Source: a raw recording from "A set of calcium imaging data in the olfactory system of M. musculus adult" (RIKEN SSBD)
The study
The authors use in vivo two-photon calcium imaging at several levels of the adult mouse olfactory system (sensory neuron cell bodies, their axon terminals in glomeruli, and mitral/tufted cells) to compare activity during nasal airflow and during odors at several dilutions.

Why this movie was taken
It is one trial of an amyl acetate series (1:100, dilution inferred from the file name) in a living, tracheotomized mouse with artificial sniffing, one cycle per 0.6 s (inferred). GCaMP3, brighter when calcium rises, is taken to report mitral/tufted cell dendrites in glomeruli (inferred). Both panels show the same 509 x 509 µm field. Left: fluorescence in gray. Right: dF/F against the mean of 48-53 s; black no change, red +30%, yellow +80%, white +150% or more, blue -25%, cyan -50%. The 88 frames, 0.429 s apart, cover 39.9 to 77.3 s of an 81 s recording. Stimulus times are not recorded; odor onset near 55 s is only inferred from signal timing in sampled trials of the series, and offset is unknown. Frames are a 3-frame running mean; dF/F is blurred by 4 µm, without detector offset subtraction. There is no motion or bleaching correction. Single sniffs cannot be resolved; fast flicker or banding may be aliasing.

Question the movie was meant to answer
Does calcium signal change across this field around the odor presentation, and if so where, when and in which direction?

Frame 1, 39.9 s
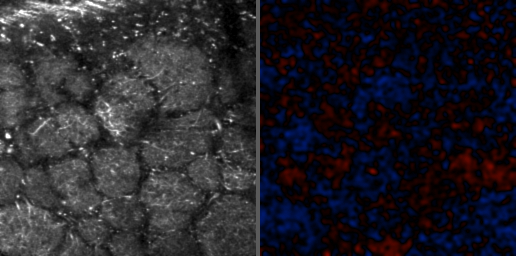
The glomerular layer of the olfactory bulb is where smell first becomes a map. Each rounded patch of neuropil is a glomerulus, set off by darker rims that probably hold unlabelled juxtaglomerular cells, and the bright threads crossing several of them are probably dendritic branches of mitral and tufted cells carrying GCaMP3. From other work, each glomerulus gathers axons from sensory neurons sharing one odorant receptor. Their glutamate excites the tufts, while local interneurons inhibit both axon terminals and dendrites, so an odor can raise calcium in some glomeruli and lower it in others. Airflow alone can also drive the circuit, because some sensory neurons respond to mechanical force, to a degree that differs between receptors (PMC13116878). The trial asks how amyl acetate changes this ongoing activity. The bulb's orientation is not recorded, so here superficial and deep mean toward and away from the streaked surface tissue, and lateral and medial only name the two side margins.

At this point, well before the inferred onset, the bulb is at rest but probably not silent. No glomerulus is strongly active: calcium departs only a few percent from the later 48-53 s reference, in both directions. Much of the fine speckle is noise, but some broader patches approach glomerular size, including a slightly lower signal in the glomerulus with the straight bright dendritic thread and in part of the rounded one with tangled bright dendrites. These may be airflow-driven fluctuations of whole tufts, although aliased sniffing or slight tissue motion could produce similar differences.

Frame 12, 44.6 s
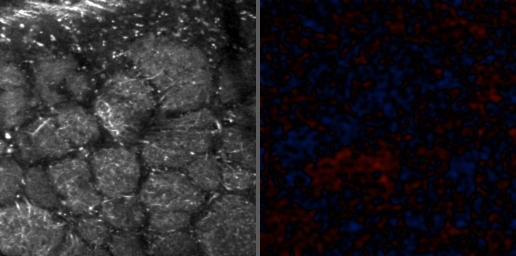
Before the inferred odor onset, the bulb fluctuates weakly, glomerulus by glomerulus. After a quieter spell around 41.6-42.9 s, two neighbouring glomeruli in the middle of the field rise together at 43.8 s, by about 5%, and the lateral deep-corner glomerulus rises with them although it does not adjoin the central one. The pair is still faintly raised at 44.6 s. The rise largely follows their outlines, while a small glomerulus beside them is low from 43.3 s, so whole tufts are probably changing calcium, which tissue motion would explain less easily. From other work, mitral and tufted cells sharing a glomerulus receive common sensory input and are coupled electrically and by spilled-over glutamate, so their dendrites tend to fluctuate together; a rise shared by separate glomeruli instead suggests common sensory input.

Airflow is a plausible source of that input. The rounded tangled-dendrite glomerulus peaks at 40.8, 42.5 and 44.2 s, close to the 1.5 s beat expected when 0.6 s sniffs are sampled every 0.43 s, so part of the flicker is probably sniff-locked activity made to look slow. Both deep-corner glomeruli also rose weakly at 40.8 s. None of this is a sustained response; it sets the baseline variation that an odor response must exceed.

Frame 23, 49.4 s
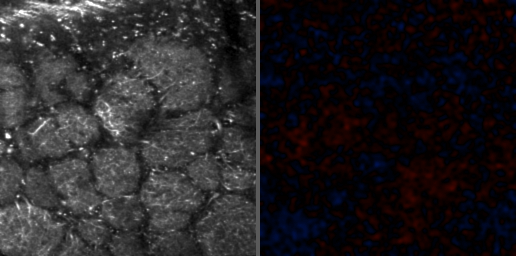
Before the inferred odor onset, the glomeruli keep fluctuating, only partly in step. The two middle glomeruli that rose together now separate: at 45.5 s only the one nearer the center stays raised, while its partner has faded, then rises again by itself at 46.3-46.8 s. Yet the central glomerulus is not alone, because the lateral deep-corner glomerulus rises with it at 45.1-45.5 s and both are below reference by 47.6 s. The adjoining glomerulus with the bright dendritic thread, partly low at 44.6 s, is weakly raised at 47.6-48.5 s, and the tangled-dendrite glomerulus dips at 46.3 and again at 48.1 s.

So adjacency is not what decides which tufts move together. Separate tufts may share airflow-sensitive input, while neighbours with different receptors receive different drive, with local inhibition possibly adding to the contrast. The tangled glomerulus's alternation fits aliased sniffing, and differing sniff phases could also stagger the other changes. Uneven, crescent-like rises leave room for slight motion.

By 49.4 s only faint, broad differences remain, partly because this moment lies within the reference window. No sustained response has begun.

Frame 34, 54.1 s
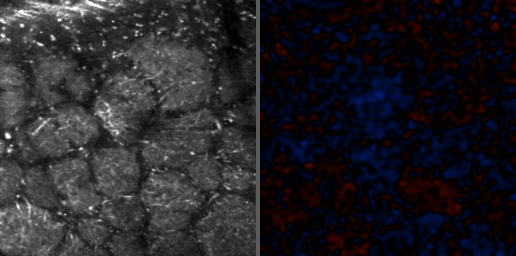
Before the inferred odor onset, calcium still rises and falls weakly in individual glomeruli, with no sustained response. At 51.1 s two adjacent middle glomeruli rise together by about 3%, with one small hotspot near +15%, and both have faded by 51.9 s. At 52.8 s several deep glomeruli, including both deep-corner ones, rise together just as briefly. Shared, brief sensory input, probably from airflow, could lift them together, so co-activation remains possible alongside the more independent changes seen earlier. Meanwhile, part of the glomerulus with the straight, bright dendritic thread stays low from 51.1 to 52.4 s, and has recovered by 53.2 s.

By 54.1 s the glomerulus with the tangled bright dendrites is slightly low, as at 52.4 s, while a lower-central one is raised and its small neighbour beneath is low. Opposite signs in neighbours argue against a field-wide brightness shift. The dips may reflect local inhibition or simply less sensory drive; these data cannot separate them, and the tangled tuft's return to low about every 1.5 s again fits aliased sniffing. At 54.1 s, now outside the reference window, departures are still no more than about 5%, so calcium has not left its baseline range.

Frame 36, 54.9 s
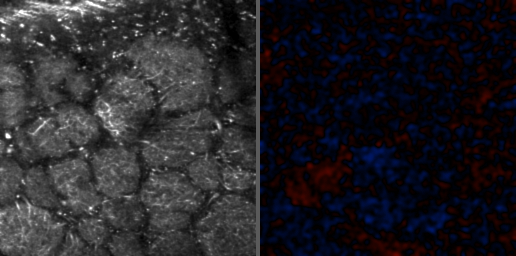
Two adjoining glomeruli, a small dim one and its larger neighbour toward the middle of the field, raise their calcium together at 54.9 s. The area was only patchily raised at 54.1-54.5 s. Now the signal fills much of the small tuft and the adjacent part of the larger one, still below +30%. The next glomerulus toward the center stays slightly low throughout, most clearly along one side, so the contrast falls near a glomerular border and a field-wide brightness change is unlikely.

This could be the first odor-driven input, since the inferred onset is near 55 s and the running mean can pull a response slightly earlier. But the rise is no larger than the baseline co-activation at 51.1 s, so airflow-driven fluctuation or aliased sniffing remains equally plausible; persistence will decide. Meanwhile the tangled-dendrite glomerulus has mostly recovered, and the lower-central one has lost its rise, as expected of brief baseline fluctuations.

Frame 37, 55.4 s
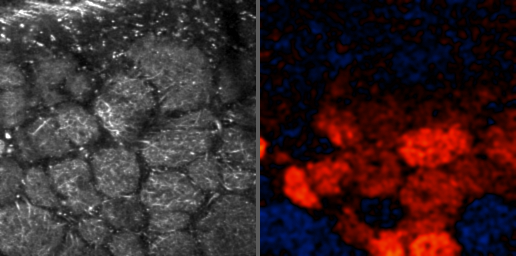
Amyl acetate has probably now reached the nose, because many glomeruli raise their calcium at once, far beyond the baseline fluctuations. The elongated tuft below the large superficial glomerulus reaches about +26%, as does the small dim tuft that was rising at 54.9 s. Two tufts at the deep edge and the glomerulus beside the straight-thread one are also clearly raised, while others rise less. The small dim tuft's earlier rise may have been the leading edge, since it is also among the first to respond in repeat trials; its neighbour's rise was within the baseline range. The glomeruli nearer the superficial tissue still look silent, but each scan runs line by line and this onset fell within one scan, so they may simply have been sampled before the input arrived.

Sensory axons probably release glutamate onto the tufts whose receptors bind this concentrated odor, so strength differs between glomeruli. One small lower-central tuft stays near baseline among raised neighbours, and both large deep-corner glomeruli fall about 5% below reference. Interneurons recruited by the active glomeruli could be inhibiting them, but loss of airflow-driven input would look alike; in other work, suppressed mitral/tufted calcium was nearly always matched by a fall in glutamate input (PMC8059884). These opposite signs follow glomerular borders while the anatomy stays in place, so motion is an unlikely cause.

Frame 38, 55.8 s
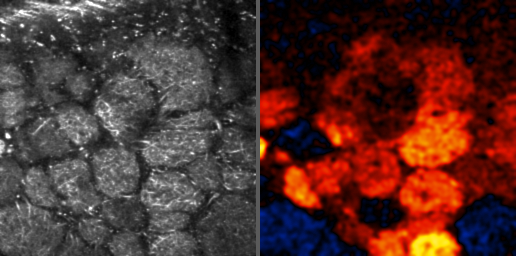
The amyl acetate response is now clearly odor-sized, and the excited glomeruli separate by strength. One tuft at the deep edge climbs to about +80%, and the elongated tuft reaches about +50%. The large superficial glomerulus and one at the lateral margin of the field, both near baseline at 55.4 s, are now about +20%. Part of their lag is only sampling, because each scan reaches them before the elongated tuft and caught them just before the onset. In repeat trials they also rise more slowly than the elongated tuft, so weaker or slower sensory drive probably adds to it. The smooth climb everywhere is partly made by the running mean: undone, it shows that the deep-edge and elongated tufts came close to full strength within one or two scans, less than a second.

Most of the rounded glomerulus between these active tufts stays near baseline, with a sharp border against them, so excitation is not simply spreading through the neuropil. The glomerulus with the straight, bright dendritic thread falls slightly below reference, no further than in its baseline dips, while the two deep-corner glomeruli remain low. Lateral inhibition through juxtaglomerular interneurons may contribute, but reduced sensory input is at least as likely. Persisting, growing signals of both signs strengthen the case for an odor response.

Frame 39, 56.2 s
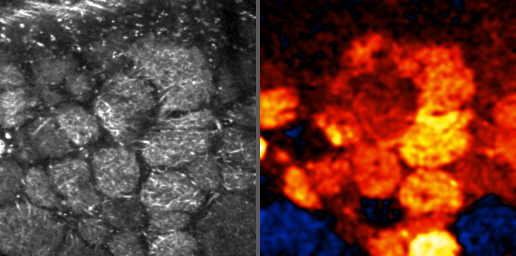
Amyl acetate input has reached its full strength in most glomeruli, and some early responders are already losing it. The deep-edge tuft is at about +113%, the elongated tuft near +65%, and the large superficial glomerulus and the one at the lateral margin pass +40%. These rises still look gradual because each image averages three scans; the underlying calcium jumped almost at once and then levelled off, and in the elongated tuft it has begun to fall. The narrow band of dendrites between the elongated and large glomeruli overtakes both and is still climbing, so it is probably a separate small glomerulus with its own input. The small dim tuft seems level at +50%, but its newest scan has already dropped steeply, so its input is probably adapting or being inhibited. The central glomerulus keeps rising, to about +36%.

The rounded tangled-dendrite glomerulus now rises to about +17% behind its still sharp border, through weaker input or out-of-focus signal from neighbours. The straight-thread glomerulus has regained baseline, so its dip was brief, and late excitation may be offsetting inhibition there. Both deep-corner glomeruli stay low.

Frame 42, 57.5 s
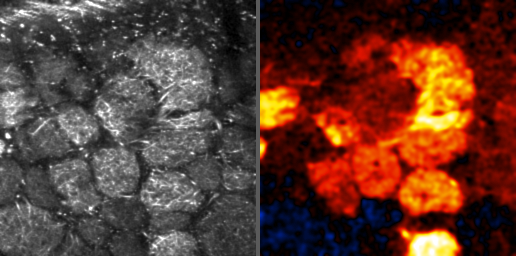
Amyl acetate input now sorts the glomeruli into transient and sustained responders. The small dim tuft, about +50% at 56.2 s, returns almost to baseline by 57.1 s, and so do a small tuft beside the deep-edge one and the tuft just above it. The elongated tuft falls more slowly, to around +40%. Meanwhile the large superficial and lateral-margin glomeruli reach about +60% and +70%, the narrow dendritic band passes +100%, and the deep-edge tuft stays strongest at nearly +130%. Odor removal alone would not explain such divergence. Receptor adaptation, or interneurons inhibiting axon terminals and tufts, probably ends the brief responses; in other work, glutamate input to these tufts also ranges from transient to sustained, with more adaptation at higher odor concentration (PMC8059884). GCaMP3's own decay means drive to the fastest must have dropped abruptly.

The tangled-dendrite glomerulus holds near +15% while the large one beside it brightens by half, so spill from that neighbour is a less likely source. Suppression eases in both deep-corner glomeruli, to baseline in one, while the small lower-central tufts become more uniformly low.

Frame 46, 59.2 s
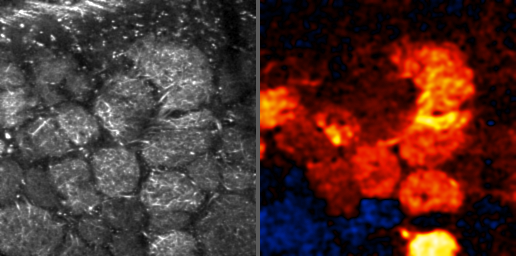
The odor response passes its peak in most excited glomeruli while inhibition, or loss of input, strengthens elsewhere. The large superficial and lateral-margin glomeruli slip from about +60-70% to roughly +45%, and the narrow dendritic band falls by a similar fraction, to about +75%. The deep-edge tuft declines proportionally less and stays at about +110%, while the tangled-dendrite glomerulus falls to about +10%. Receptor adaptation and presynaptic inhibition of sensory axons probably contribute; odor removal is possible, but the lasting deep-edge activity does not suggest a common end.

The deep-corner glomerulus nearest the lateral margin and the small lower-central tufts settle about 7% below reference. The straight-thread glomerulus has crept up and reaches about +14% at 59.2 s, perhaps through late input or relief from inhibition. In its adjoining neighbour, one side stays above +70% while the rest is near +26%; those dendrites may belong to differently driven cells, or a second glomerulus may overlap there.

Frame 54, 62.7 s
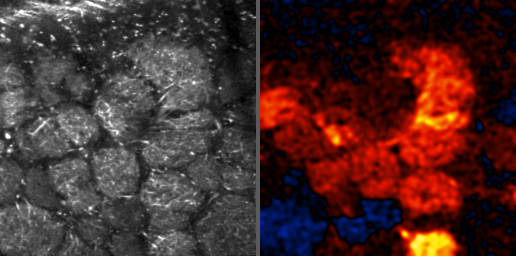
The glomeruli have settled into a slowly declining plateau, with excitation and suppression coexisting. From 59.2 to 62.7 s the lateral-margin and large superficial glomeruli both fall from about +45% to +30%, the narrow dendritic band from +75% to +55%, and the deep-edge tuft from +110% to about +80%. The elongated tuft, which fell earlier, now holds near +26-30%. GCaMP3 should decay well within these 3.5 s, so such signals need continuing drive, probably odor input renewed by repeated sniffs. Gradual declines fit adaptation and presynaptic inhibition better than an abrupt odor offset.

The glomerulus beside the central one, toward the lateral margin, strengthens slightly at 60.5-61.4 s, then partly subsides; slow network fluctuation or aliased sniffing could cause this. The straight-thread glomerulus keeps its weak, late elevation. In its neighbour, the hotspot persists at about +60%, supporting a separately driven dendritic group.

The lateral deep-corner glomerulus and small lower-central tufts remain low, whereas the tuft just above the deep-edge responder, excited only briefly at the start, stays near baseline, so suppression too is local.

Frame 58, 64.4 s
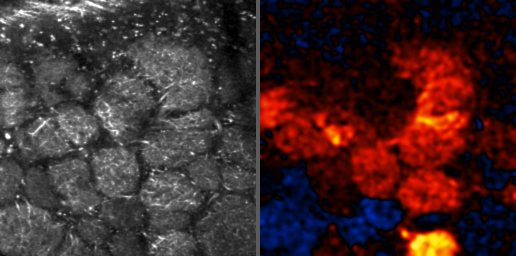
The excited plateau thins unevenly while suppression deepens in a few tufts. The glomerulus beside the central one, toward the lateral margin, loses most of its roughly +20% rise between 63.1 and 64.0 s and stays at about +7% at 64.4 s. The central glomerulus only dips at 64.0 s and then recovers. The small dim tuft on its other side, an early transient responder, is now about 5% low. This pair probably loses sensory drive through adaptation, or is more strongly inhibited. Because the straight-thread glomerulus holds its late rise and the deep-edge tuft stays near +70%, a common odor offset is unlikely.

The small lower-central tufts deepen to about 8% below reference, and the lateral deep-corner glomerulus stays low at a steady level. The opposite corner is only patchily low and stays within its baseline range, and so does the tuft above the deep-edge responder. Suppression therefore belongs to particular glomeruli rather than to every neighbour of an active one, which would suit selective loss of airflow-driven input as well as local inhibition.

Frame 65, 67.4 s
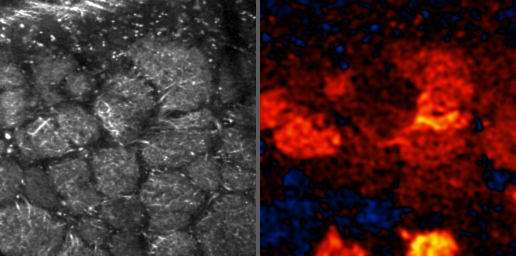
The odor circuit changes state at 67.4 s. Until 67.0 s it drifts: the central glomerulus fades, its neighbour toward the lateral margin rises to about +20% and slips back, and suppression in the lateral deep corner eases. Then several tufts turn at once. The central glomerulus, that neighbour and the large glomerulus between the elongated and deep-edge tufts, all sustained responders, drop to below +10%. The straight-thread glomerulus climbs from about +18% to +30%, joined by a deep-edge group beside the lateral corner that had begun rising faintly. A small superficial tuft and one at the medial margin rise less.

This shared switch probably marks odor offset: falling tufts lose sensory drive while rising ones escape inhibition or rebound. In two repeat trials the same glomeruli switch the same way, again 12 s after the response began, so it is locked to the stimulus protocol and is not a spontaneous change, although a timed change in airflow could do the same. Opposite signs argue against a brightness shift. Lingering odor or airflow may hold up the narrow dendritic band and the strong deep-edge tuft, still near +65%. In the straight-thread's neighbour, the hotspot fades sharply, supporting a separate dendritic group.

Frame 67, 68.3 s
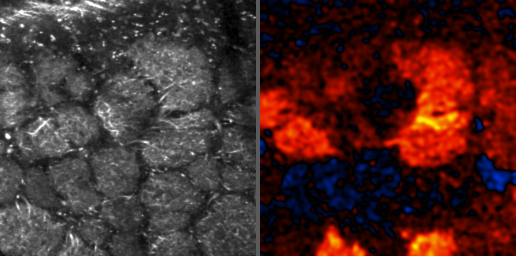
The change that began at 67.4 s now reads as a reorganization rather than a simple decay. Suppression lifts within two frames in the lateral deep-corner glomerulus and the small lower-central tufts, which return to near baseline, and the opposite corner rises to about +10%. Meanwhile the central glomerulus and its lateral neighbour go slightly below reference, as does part of the tangled-dendrite glomerulus, and a tuft at the medial margin that had been near baseline drops by about 8%. The straight-thread glomerulus and the deep-edge group hold at about +30% and +40%.

Odor offset could do this: tufts held down are released from inhibition or regain airflow-driven input, while formerly driven ones lose input and undershoot. The elongated tuft moves from about +20% to nearly +30%, but it wandered that much on the plateau, so this is not yet a rebound. Changed airflow, or a shift in network inhibition with odor still present, remains possible.

The deep-edge tuft weakens to just below +50%, the hotspot beside the straight-thread glomerulus is almost gone, and the small superficial tuft is still raised by about 20%.

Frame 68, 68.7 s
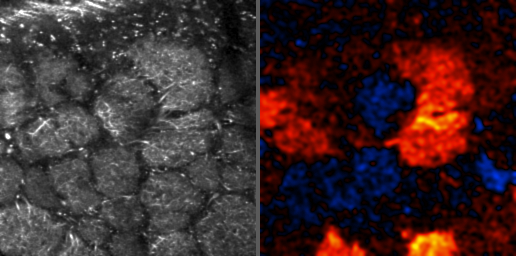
Suppression now deepens in the middle of the bulb, and much of the rebound that came with the switch is already fading. The tangled-dendrite glomerulus, only patchily low at 68.3 s, falls about 5% below reference across most of its tuft, the central glomerulus becomes more uniformly low, and the newly suppressed tuft at the medial margin reaches -10%. Clearing odor-evoked calcium alone would return a tuft to baseline; going below it suggests that ongoing, airflow-driven activity has also dropped, through inhibition or adapted sensory input. In other work such suppression usually accompanied reduced glutamate input (PMC8059884). Bleaching should not be this abrupt or follow glomerular borders.

The straight-thread glomerulus falls from about +30% to +17%, and the rises in the small superficial tuft and along the medial margin vanish, so these gains were brief, as a rebound or short airflow-driven burst would be. The elongated tuft, large superficial glomerulus and narrow dendritic band nearly hold their level, as does the deep-edge tuft. Drive to these glomeruli has therefore outlasted the switch, perhaps from lingering odor or airflow, so odor offset at 67.4 s is likely but not proven.

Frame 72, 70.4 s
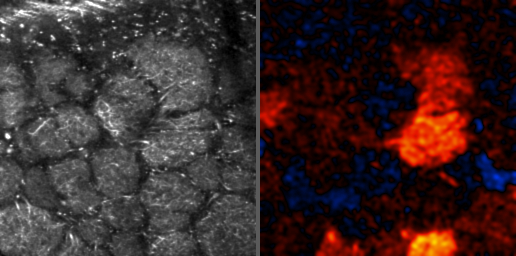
The bulb keeps reorganizing, as the rebound in the straight-thread glomerulus runs out while the elongated tuft gains. The straight-thread tuft declines from about +17% almost to baseline, the deep-edge group beside the lateral corner falls to about +18%, and the lateral-margin glomerulus weakens too. GCaMP3 clears faster than this, so their drive probably tapers, as adaptation or a spent rebound would do. The tangled-dendrite tuft instead returns to baseline between 69.1 and 69.6 s and turns patchily low again by 70.4 s, an alternation close to the 1.5 s beat of aliased sniffing that need not mean release from inhibition. The central glomerulus and its lateral neighbour recover only in part, and the medial-margin tuft stays low.

The elongated tuft strengthens from about +25% to +35% from 69.6 s while the large superficial glomerulus slips below +20%, so adjoining tufts remain separately driven. A similar late rise occurs in repeat trials. It cannot be leftover calcium: input is continuing or has resumed, from lingering odor or airflow. The narrow dendritic band loses its lead, so its drive is fading, whereas the deep-edge tuft holds above +50%.

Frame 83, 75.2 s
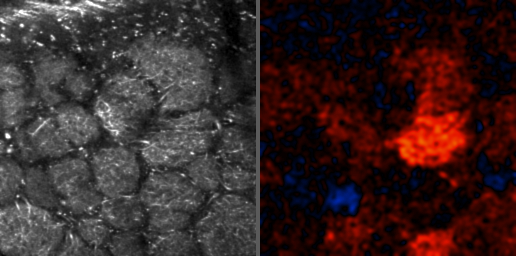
The remaining odor drive is now draining from most excited glomeruli, and the two persistent responders part ways. The deep-edge tuft declines steadily from about +55% to about +20%, while the elongated tuft climbs a little further to about +38% and then loses little, becoming the strongest. The large superficial, lateral-margin and deep-edge corner glomeruli also fade. GCaMP3 should clear faster than this, so input is probably tapering as odor washes out or receptors adapt. The elongated tuft must still be driven, perhaps by high-affinity receptors reading residual odor, or by airflow.

Suppression becomes concentrated in the deep part of the central glomerulus's lateral neighbour, which falls to about -10% from 73.0 s while the rest nears baseline; that sharply bounded part may be a separate tuft with its own inhibition or lost input. A small lower-central tuft, once suppressed, instead rises briefly to about +12% at 75.2 s.

The tangled-dendrite glomerulus alternates between near baseline and slightly raised roughly every 1.5 s, about the period expected from aliased sniffing, so airflow probably drives it again.

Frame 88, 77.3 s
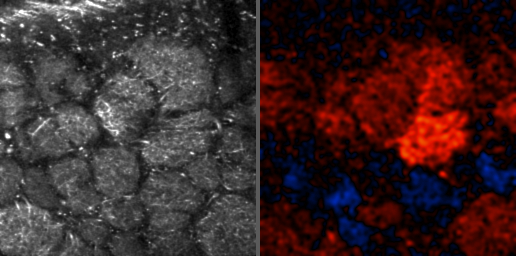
Odor-evoked drive has now almost left the deep-edge tuft, which sinks from about +20% to near baseline, while the neighbouring elongated tuft slips only slightly and stays near +30%. Because a single odor washout would reach both, their receptors or local circuits probably differ in how long they keep responding, although airflow may sustain the elongated one.

Suppression, which had become concentrated by 75.2 s, appears in more places. A small lower-central tuft that had been briefly raised falls about 7% below reference from 76.4 s, and the large glomerulus between the elongated and deep-edge tufts turns slightly low by 77.3 s. At 77.3 s the tangled-dendrite glomerulus rises throughout and the large superficial one strengthens. Opposite signs in adjoining glomeruli fit local inhibition or differing airflow input, but this last image averages fewer scans, so noise and aliased sniffing stand out more and its changes should not be read as lasting.

Over the trial, calcium rose or fell glomerulus by glomerulus from about 55.5 s, reorganized near 67.5 s, and has not fully returned to baseline; odor offset at the reorganization is likely but its timing was not recorded.

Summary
Each glomerulus gathers sensory axons that, from other work, share one odorant receptor. They excite mitral/tufted dendrites, where GCaMP3 probably reports calcium, while interneurons inhibit axons and dendrites. (Lateral and medial here only name side margins of the field.) From 39.9 to 54.9 s, glomeruli fluctuated by about 5% or less, singly or in groups, some at the 1.5 s beat expected from aliased sniffing. Many glomeruli then rose abruptly, half-way by about 55.5 s, as two deep-corner glomeruli fell slightly; the gradual look of the rise is partly frame averaging. The excited tufts then diverged: the small dim tuft was nearly back to baseline by 57.1 s, while the large superficial and lateral-margin glomeruli peaked near +60-70% at about 57 s and the deep-edge tuft near +130%. A declining plateau with patchy suppression lasted to 67.0 s. At 67.4-68.3 s the pattern reorganized: central tufts fell below reference, suppressed lower-central tufts recovered, and others rose anew. Activity then drained unevenly; at 77.3 s the elongated tuft was still near +30%. Adaptation and local inhibition probably shape these courses, but neither was measured.

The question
Yes, calcium changes across the field, glomerulus by glomerulus and in both directions. Frames at 39.9 and 54.9 s show the weak baseline range; 55.4-59.2 s show strong rises in the large superficial, narrow-band, elongated, lateral-margin and deep-edge tufts, with falls of under 10% in the lateral deep corner and small lower-central tufts. Frames at 67.4-68.3 s show partial reversal, and 77.3 s shows incomplete return. Two repeat trials give the same pattern and the same reversal 12 s after the response begins, so both events follow the stimulus protocol and the second is probably odor offset. Stimulus times are still missing, sniffs are aliased, and line scanning blurs which glomerulus responds first. Without an airflow-only control, odor specificity is unproven, and inhibition cannot be separated from lost sensory input, which other work favors (PMC8059884).

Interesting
1. The straight-thread glomerulus, only weakly raised during the plateau, and a deep-edge group beside the lateral corner jump to about +30% and +40% at 67.4-68.3 s, as several driven tufts fall. This could be an off response or rebound from inhibition. The rise is certain and repeats across trials; its link to odor offset is likely but not shown. Recording valve times and varying odor duration would test it.

2. A hotspot within the straight-thread's neighbour stays far above its surroundings from 55.8 s, then falls from about +50% to +10% between 67.0 and 68.3 s. Differently driven dendrites, or an overlapping second glomerulus, could explain it. It is local and repeats across trials. Z-stacks and sparse labelling of single mitral/tufted cells would help.

3. The elongated tuft regains calcium from 69.6 s, from about +25% to +38%, and outlasts the deep-edge tuft, which was far stronger. It may read residual odor or airflow. The rise is clear and recurs in the repeats, its cause uncertain. Clean-air trials, a dilution series and imaging of its sensory axon terminals could separate these.

